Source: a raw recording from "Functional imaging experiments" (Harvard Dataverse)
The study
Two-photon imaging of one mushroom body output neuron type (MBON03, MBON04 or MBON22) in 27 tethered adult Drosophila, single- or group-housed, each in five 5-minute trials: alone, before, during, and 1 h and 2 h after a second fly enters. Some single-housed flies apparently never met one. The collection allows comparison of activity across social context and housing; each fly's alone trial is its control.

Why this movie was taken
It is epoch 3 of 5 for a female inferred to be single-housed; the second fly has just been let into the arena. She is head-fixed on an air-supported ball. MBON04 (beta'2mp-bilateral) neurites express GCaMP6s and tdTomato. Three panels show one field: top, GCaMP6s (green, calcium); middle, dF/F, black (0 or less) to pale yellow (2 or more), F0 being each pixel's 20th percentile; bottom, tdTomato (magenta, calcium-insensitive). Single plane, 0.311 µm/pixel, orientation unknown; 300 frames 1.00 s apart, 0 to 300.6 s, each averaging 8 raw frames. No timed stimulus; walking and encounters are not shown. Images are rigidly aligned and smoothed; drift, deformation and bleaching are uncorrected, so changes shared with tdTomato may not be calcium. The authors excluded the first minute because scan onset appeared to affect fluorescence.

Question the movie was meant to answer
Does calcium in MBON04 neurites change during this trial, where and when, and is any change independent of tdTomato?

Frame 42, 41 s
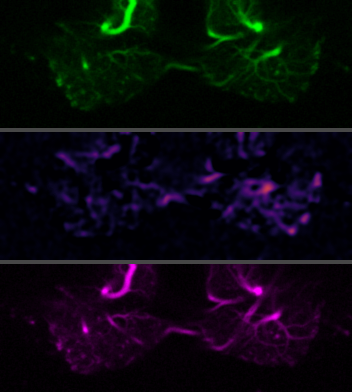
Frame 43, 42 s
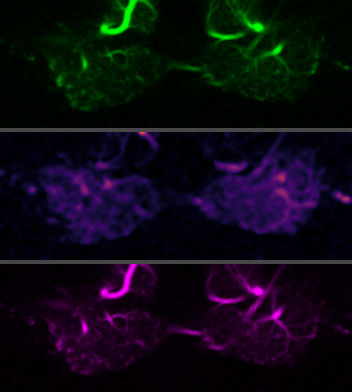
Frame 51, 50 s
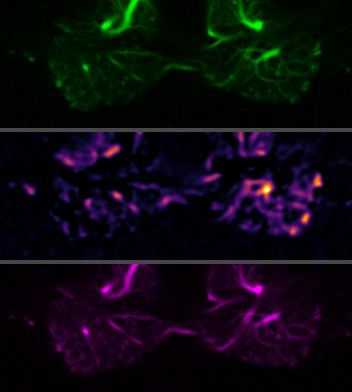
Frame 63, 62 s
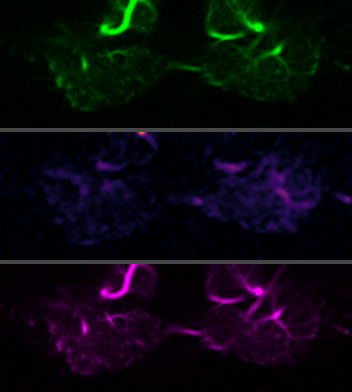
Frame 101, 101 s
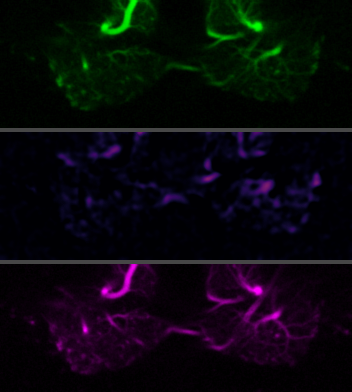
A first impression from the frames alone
Brain displacement seems to have a preferred order around each calcium rise: one direction at onset, the opposite direction late or during the fall. Two recurring slices are visible. One has an arched bridge and ringed root (41, 50, 68, 85, 101, 171, 197, 257, 284, 301 s). The other has a bright arc, long oblique process and bridge-end spot (93, 163, 180, 205, 231, 243, 275, 283, 292 s). On the sheets the first often coincides with or closely precedes a noted onset (41, 69, 86, 101, 170, 256, 284, 300 s). The second often falls late in a rise or just after it (93, 163, 180, 205, 231, 243, 275, 290 s). The notes link onsets to movement but not to its direction. If it holds, it suggests a stereotyped motor or postural cycle, for example effort then relaxation, with MBON04 active in one phase. Exceptions exist: 124 to 125 s starts in the second slice, and 206 and 265 s show the first slice with low calcium.

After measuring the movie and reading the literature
Brain shifts one way as calcium rises
In one tethered fly, the brain usually slips in one consistent direction when calcium in a learning-related neuron rises and is back near its usual position when calcium falls; the cause, perhaps a movement by the fly, was not seen.

MBON04 is an output neuron of the mushroom body, the fly's learning centre. The first reader proposed that the brain shifts one way when its calcium rises and the opposite way late or at the fall. Two tests could not be run: alignment to behaviour, and a second fly. Cause and generality are therefore untested.

The two slices are real. One axis carries 69% of the image change in the calcium-insensitive channel, and all 19 times listed by the reader fall on the expected side. In this movie the brain moved toward slice A in 10 of 11 rises and toward B in 14 of 15 falls, beyond circularly shifted data. A stricter detector with four rises was not significant.

Changing slice could itself change the calcium reading. From images of similar slice elsewhere in the movie, slice predicts 0.067 of the 0.188 log-unit step at rises, so it contributes but is a minority. With slice removed, 11 of 12 rises here were still A-ward (p=0.001) and 12 of 13 falls B-ward (p=0.049); at the strictest threshold neither was significant. In three other trials of the same fly, the rise half repeats (18 of 21), more weakly with slice removed (16 of 27, p=0.02). The fall half does not repeat with slice removed (17 of 35; 12 of 36).

The 'opposite direction' is best read as return to, or near, rest. B visits are not tied to falls (16 of 51, 14.4 expected), whereas A visits are enriched at rises (25 of 75, 15.1 expected, p=0.001) and depleted at falls (9 against 18.1). Position after falls resembles that before rises, and the 1 h trial has no B visits. Nor is A sufficient: 50 of 75 visits have no rise nearby.

What is seen is that excursions in one direction coincide with calcium rises more often than chance, in one fly, in four trials including when alone. What is inferred is that an effort or posture change moves the brain while MBON04 is active. This fits a review I opened reporting strong walking-related activity in dopamine neurons of the beta'2 compartment. What is left as new is the fixed direction around MBON04 rises. Frame averaging and alignment prevent any claim about which comes first.

The record does not mention this; the paper was not found. The practical lesson is a caution: slice and calcium are coupled in time, so focus correction can create or remove signal. The deposited treadmill data and other MBON04 flies would decide it.

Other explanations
1. Residual slice contamination. As sole cause of the rise half, about 15%; as main cause of the fall half in other trials, about 50%. For: signed position tracks calcium level (r=-0.67, -0.49, -0.32 in alone, before, during); tdTomato components explain 29-62% of calcium variance; slice predicts about 19-36% of the rise step and 26-37% of the fall step in the same-plane trials. Against: most of each step remains; the rise half survives removal, though not at the strictest threshold.
2. A true two-direction cycle with an opposite effort at the fall, about 10%. For: in this movie B-ward change at falls in 14/15 and 12/13 slice-removed. Against: B visits not tied to falls and no B visits in the 1h trial.
3. Chance alignment of two slow rhythms in one fly, about 10%. For: few events, roughly regular excursions, several tests run. Against: circular shifts and three further trials.
4. Social contact as cause, under 5%: present in alone and before.

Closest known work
Nearest opened: PMC7873103 (passages read), review stating that beta'2 and other mushroom body dopamine neurons are strongly active in walking. Same: movement-linked activity in this compartment. Differs: dopamine neurons, no MBON04, no displacement. Left as new: a signed brain displacement coinciding with MBON04 rises in one fly.
PMC10168698 (passages read): brain-wide activity tied to walking, movement artefacts corrected; no MBON04 displacement result in the passages read.
PMC9518861 (passages read): behaviour-driven artefacts shared by red and green channels in moving worms; same confound, no ordered direction.
PMC7606933 (passages read): bumblebee mushroom body extrinsic neurons follow walking state; electrophysiology.
PMC4416108 (passages read): two-photon odour imaging of M4/6 neurons including this type; movement said to be small.
PMC7318612 (search abstract only): z-motion correction in mice.

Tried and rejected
Missing tests, first: alignment to treadmill, leg and proboscis video (not available here, so cause untested) and a second fly (not offered).
Went against the reading: strict detector not significant in 'during'; absolute A position at rises not significant here; after regression, falls in the other trials moved A-ward in 24/36; neighbour-image control null for falls in other trials and for rises at threshold 0.12; B visits unrelated to falls and equally frequent at rises (11/51 against 11.0); two thirds of A visits (50/75) have no rise nearby; only 27/32 rises and 28/39 falls passed the matched-image filter, which random times pass at 23-38%, so it is weak evidence. The nominal binomial p in a check was replaced by circular shifts. 2h rises moved A-ward in 6/9 but its sign is uncertain. Some fall baselines in a check were nan because the event sits near the excluded start. P values are not corrected for multiple testing.
Processing: each frame averages 8 raw frames and images are rigidly aligned and smoothed. This could blur order within about 1 s, so no lead or lag is claimed; the prior-slice step estimate shows slice change alone gives a minority of the calcium step. The two slices were picked from stills, but the axis was recomputed on all frames.

